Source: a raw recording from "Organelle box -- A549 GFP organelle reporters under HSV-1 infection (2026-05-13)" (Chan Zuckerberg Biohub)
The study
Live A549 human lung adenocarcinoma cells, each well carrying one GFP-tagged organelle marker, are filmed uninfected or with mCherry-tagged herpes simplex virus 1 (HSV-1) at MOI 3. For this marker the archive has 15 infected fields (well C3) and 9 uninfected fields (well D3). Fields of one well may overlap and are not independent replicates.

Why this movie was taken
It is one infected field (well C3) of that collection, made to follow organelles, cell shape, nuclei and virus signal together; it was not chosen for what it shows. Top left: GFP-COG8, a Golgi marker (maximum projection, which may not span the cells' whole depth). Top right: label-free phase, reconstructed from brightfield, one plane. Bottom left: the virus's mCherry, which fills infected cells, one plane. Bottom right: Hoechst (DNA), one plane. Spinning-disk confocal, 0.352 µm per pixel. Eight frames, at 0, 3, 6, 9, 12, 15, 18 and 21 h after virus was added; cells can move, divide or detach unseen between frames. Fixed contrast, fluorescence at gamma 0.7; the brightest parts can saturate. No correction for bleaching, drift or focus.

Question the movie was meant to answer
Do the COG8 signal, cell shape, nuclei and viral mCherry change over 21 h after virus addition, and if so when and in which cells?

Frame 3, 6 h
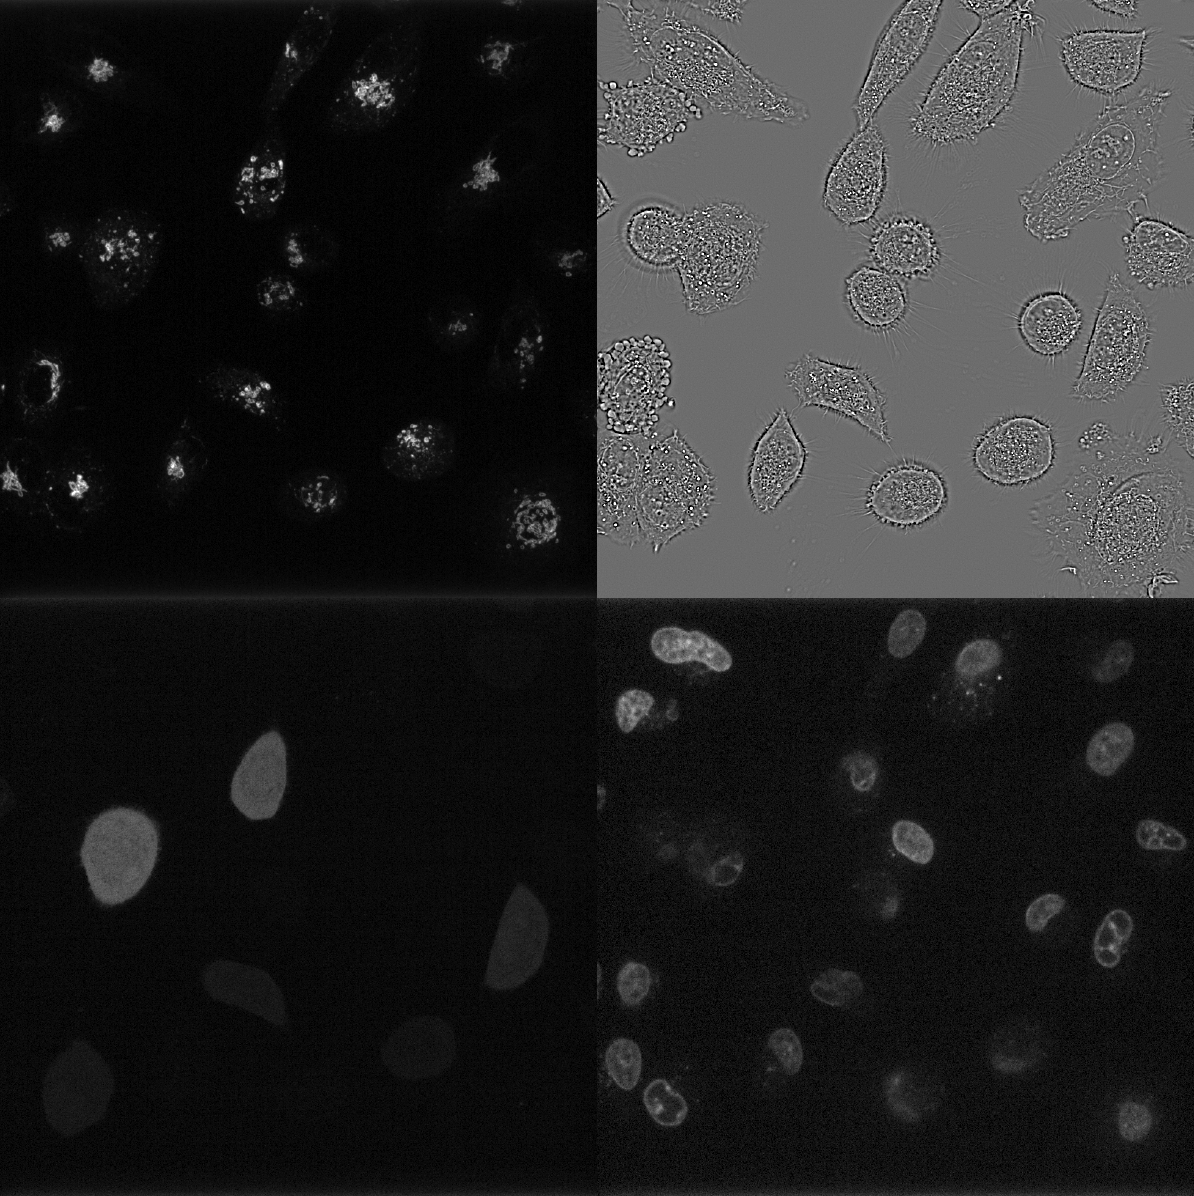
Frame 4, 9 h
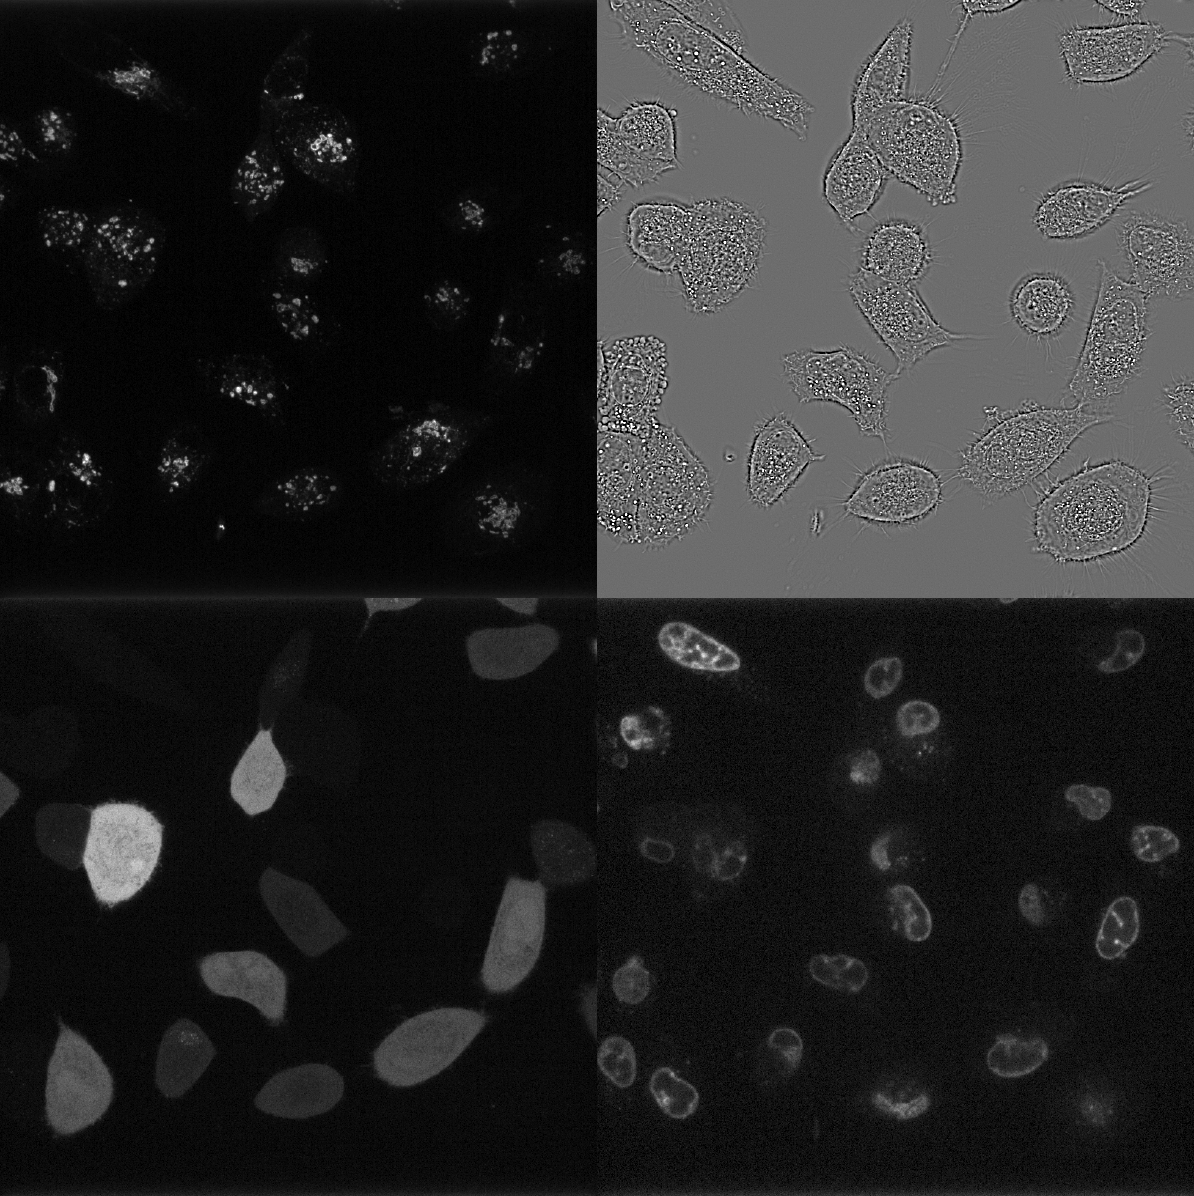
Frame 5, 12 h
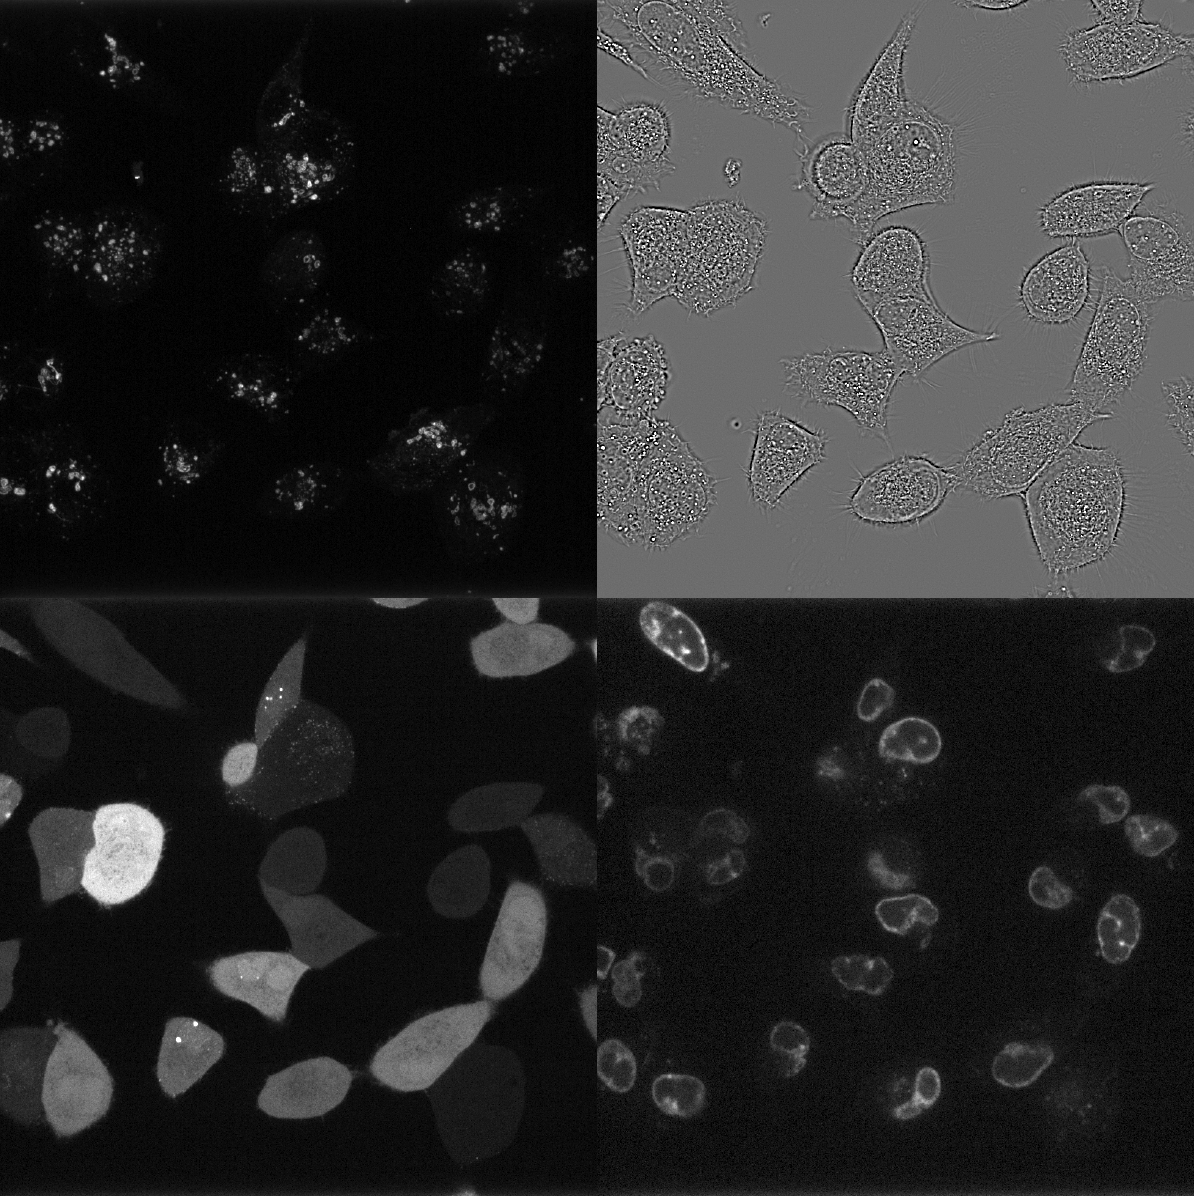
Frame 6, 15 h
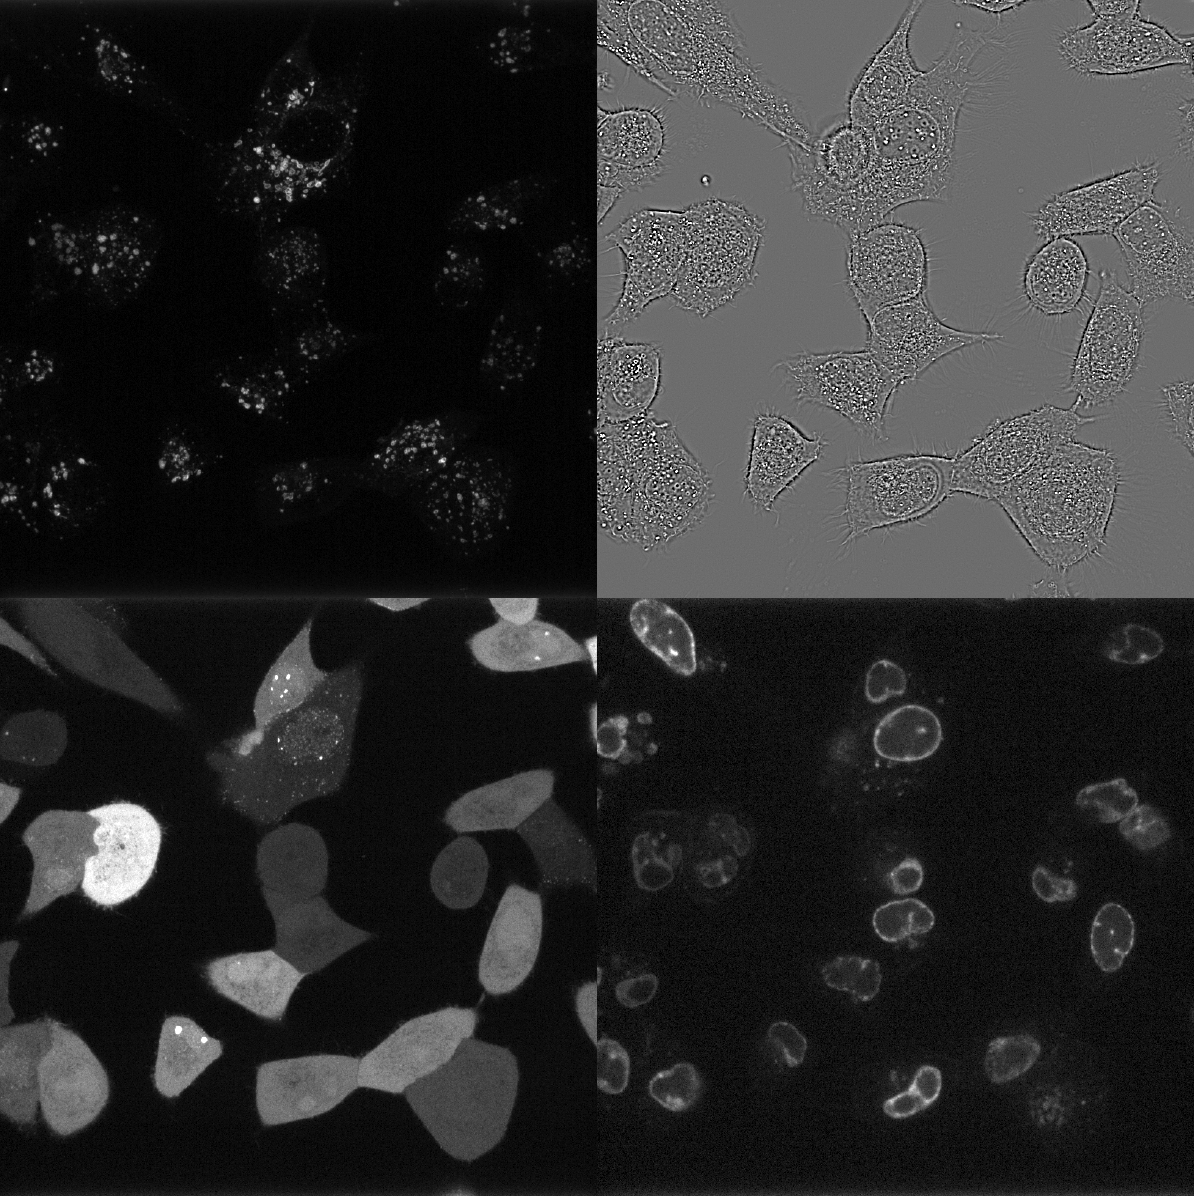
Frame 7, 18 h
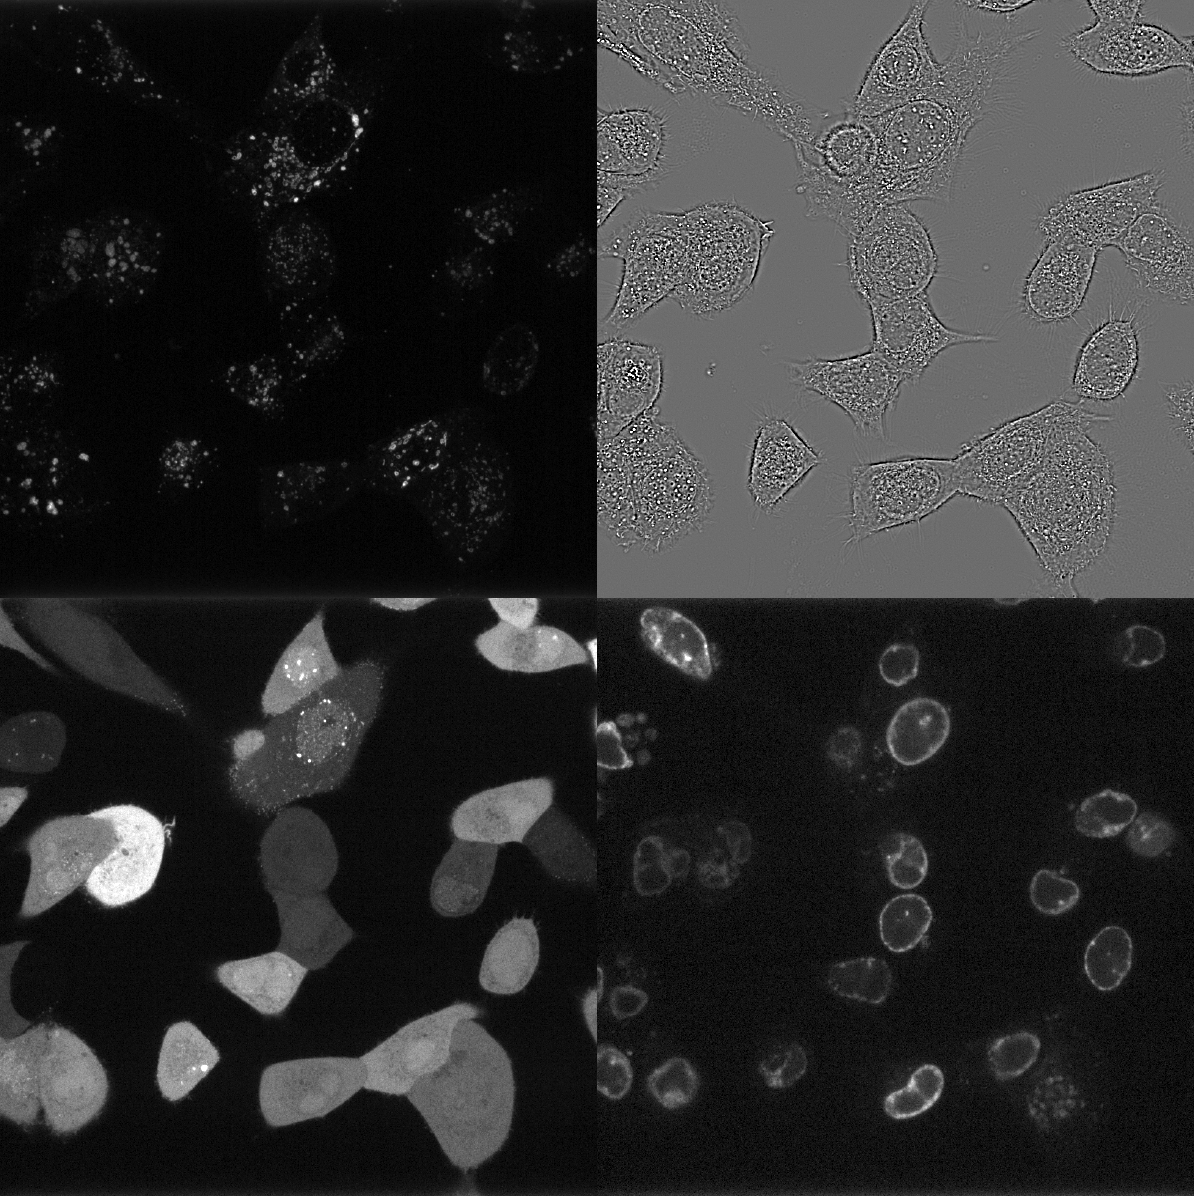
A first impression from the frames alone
Nuclear clearing is already plain while the viral reporter is at or barely above background. Seen: Hoechst becomes a rim or strands around a dark interior in three cells while their mCherry is barely detectable. The left-edge cell also scatters its Golgi, yet is only very faintly filled by 21 h. Known: HSV-1 replication compartments displace host chromatin. Inference: either the reporter lags nuclear remodelling, or some cells undergo extensive viral remodelling with weak reporter expression. Scoring infection by reporter would then misclassify cells as uninfected. The 3 h interval cannot give the order of events.

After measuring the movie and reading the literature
Some HSV-1 nuclei clear while reporter is faint
In one herpes-infected cell, and less clearly in two others, the DNA is pushed to the nuclear edge while the red virus reporter is still very faint, but at least 11 of 45 tracked cells show the reporter before any visible nuclear change, so a late reporter is not the rule.

HSV-1 replication compartments push host chromatin to the nuclear edge. The first reader saw such nuclei with barely visible viral mCherry and asked whether the reporter lags, or some cells remodel with little reporter. No viral DNA or protein is stained here, so cause is untested.

The sighting is real but uneven. With display gamma undone and illumination subtracted, 562 uninfected nuclei gave a maximum mCherry of 1.83 and a 99th percentile rim/centre ratio of 1.42; none exceeded both. The right-edge cell at 6 h (ratio 1.18, mCherry 2.25) and upper-left cell at 9 h (1.21, about 5) show strands by eye, but neither ratio is abnormal and both already have detectable reporter, brightening within 3 h. The left-edge cell is the strong case: a clean ring at 15, 18 and 21 h (ratios 2.2-3.4), scattered COG8, and mCherry of 2-4.5 where field medians reach 240-380. Neighbour halo supplies part of that, but a step of +2.2 to +3.8 at its own edge, against 0 to +1.3 earlier, supports faint expression.

Does the reporter usually lag? Automatic tracking of 61 nuclei in four fields put the reporter first in 31 of 45 classifiable nuclei, the same frame in 13, clearing first in 1. My hand check weakened this: only 15 of the 31 were truly uniform at the first reporter frame, 9 were already restructured and 7 out of focus. Four of the 15 sit against bright neighbours, leaving 11. So at least 11 of 45 show reporter before visible clearing. That excludes a universal lag; the usual order stays unresolved. Other settings gave up to 5 clearing-first nuclei, and 9 of 48 with a bright, eye-level cut, so the reader's warning about misclassification holds for scoring by eye.

Persistent weak cells are rare: 1 of 69 nuclei below 5 units at 21 h, and two milder ones. Late infection, weak expression, a damaged reporter, or stress chromatin in a cell granular from 0 h remain open. Single Hoechst and mCherry planes could hide or create early strands, though not easily a ring over three frames; the COG8 projection does not affect the Hoechst or mCherry result.

The record has no paper. The nearest opened work filmed Hoechst with EYFP-ICP4 and found compartment growth and marginalisation concurrent (PMC6832731); variable timing and level of viral expression is established (PMC6570482). I found no cell-by-cell comparison of clearing with a whole-cell reporter, but the result follows from these facts: onset heterogeneity plus one notable dim cell.

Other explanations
1. Reporter generally lags nuclear remodelling: contradicted as a universal rule by 11 of 45 hand-checked, halo-checked tracks; up to 9 already-restructured nuclei could hide a lag shorter than 3 h. About 10% as the usual order; about 30% that some cells truly clear first.
2. A distinct subset remodels with persistently weak reporter: 1 of 69 segmented nuclei below 5 units at 21 h, plus two milder cells. Late secondary infection, weak expression or a damaged reporter are not separable. About 12% as a distinct class.
3. Cell C's ring is stress or early apoptotic condensation: it is heavily granular/blebbed from 0 h, before any reporter. Against: uniform nucleus for 12 h, then ring, Golgi scatter and faint reporter together, and the cell smooths rather than fragments. About 20%.
4. Focus or single-plane artefact: 0 h is blurred and 7 of 31 checked nuclei were out of focus at the key frame; yet only 6 of 562 uninfected nuclei exceed 1.42. Unlikely for C over three frames; about 15% for the early strands in A and B.
5. C's mCherry is only bleed-through: halo is of similar size, against it the step at C's edge. About 10%; C would then have no reporter.

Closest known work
Nearest: PMC6832731 (opened, passages): live Hoechst with EYFP-ICP4 HSV-1 in Vero, 10 min interval; compartments enlarge from about 4 hpi with concurrent chromatin relocation to the periphery. Same nuclear change; differs in reporter (nuclear viral protein) and cell line, and no dim-cell analysis in the passages read. Left as new: only the cell-by-cell comparison of Hoechst clearing with a whole-cell mCherry reporter in A549, and one very dim cell.
PMC8673650 (opened, passages): Hoechst marginalisation at 4, 8, 12 hpi with VP26-mCherry; different question.
PMC6570482 (opened, passages): extreme variability in timing and level of viral gene expression with ICP4-YFP, including abortive cells; no chromatin ordering in the passages read.
PMC7948757 (opened, passages): eYFP-ICP0/gC-mCherry stages vary between cells; Golgi fragments late.
PMC10374626 (opened, passages): single-cell heterogeneity in fixed HeLa.
PMC5378911, PMC5676043, PMC12153267 (search abstracts only): marginalisation, cell-to-cell variability, heterogeneous late-protein reporter.

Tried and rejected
Judging dimness by display level: rejected, linearised mCherry detects reporter in A and B. Rim/centre alone: misses strands (A at 6 h; 9 of 31 hand-checked nuclei), so the automatic 31 of 45 reporter-first is not used as the claim. p90/p10 at 1% false positives: 59 of 61 uninformative. Single-frame calls: 4 of 84 infected-well nuclei pass at 0 h, so two consecutive frames after 0 h were required. mCherry beside bright cells: 4 of 15 removed as possible halo. Clearing-first tracks in C3_6 and C3_15 have borderline ratios (1.68 then 1.41; 1.52), not decisive. Not done: blinded scoring, hand check of the same-frame tracks, the other 11 infected and 7 uninfected fields. Cannot be run here: z-stacks, viral DNA/protein stains, shorter interval.

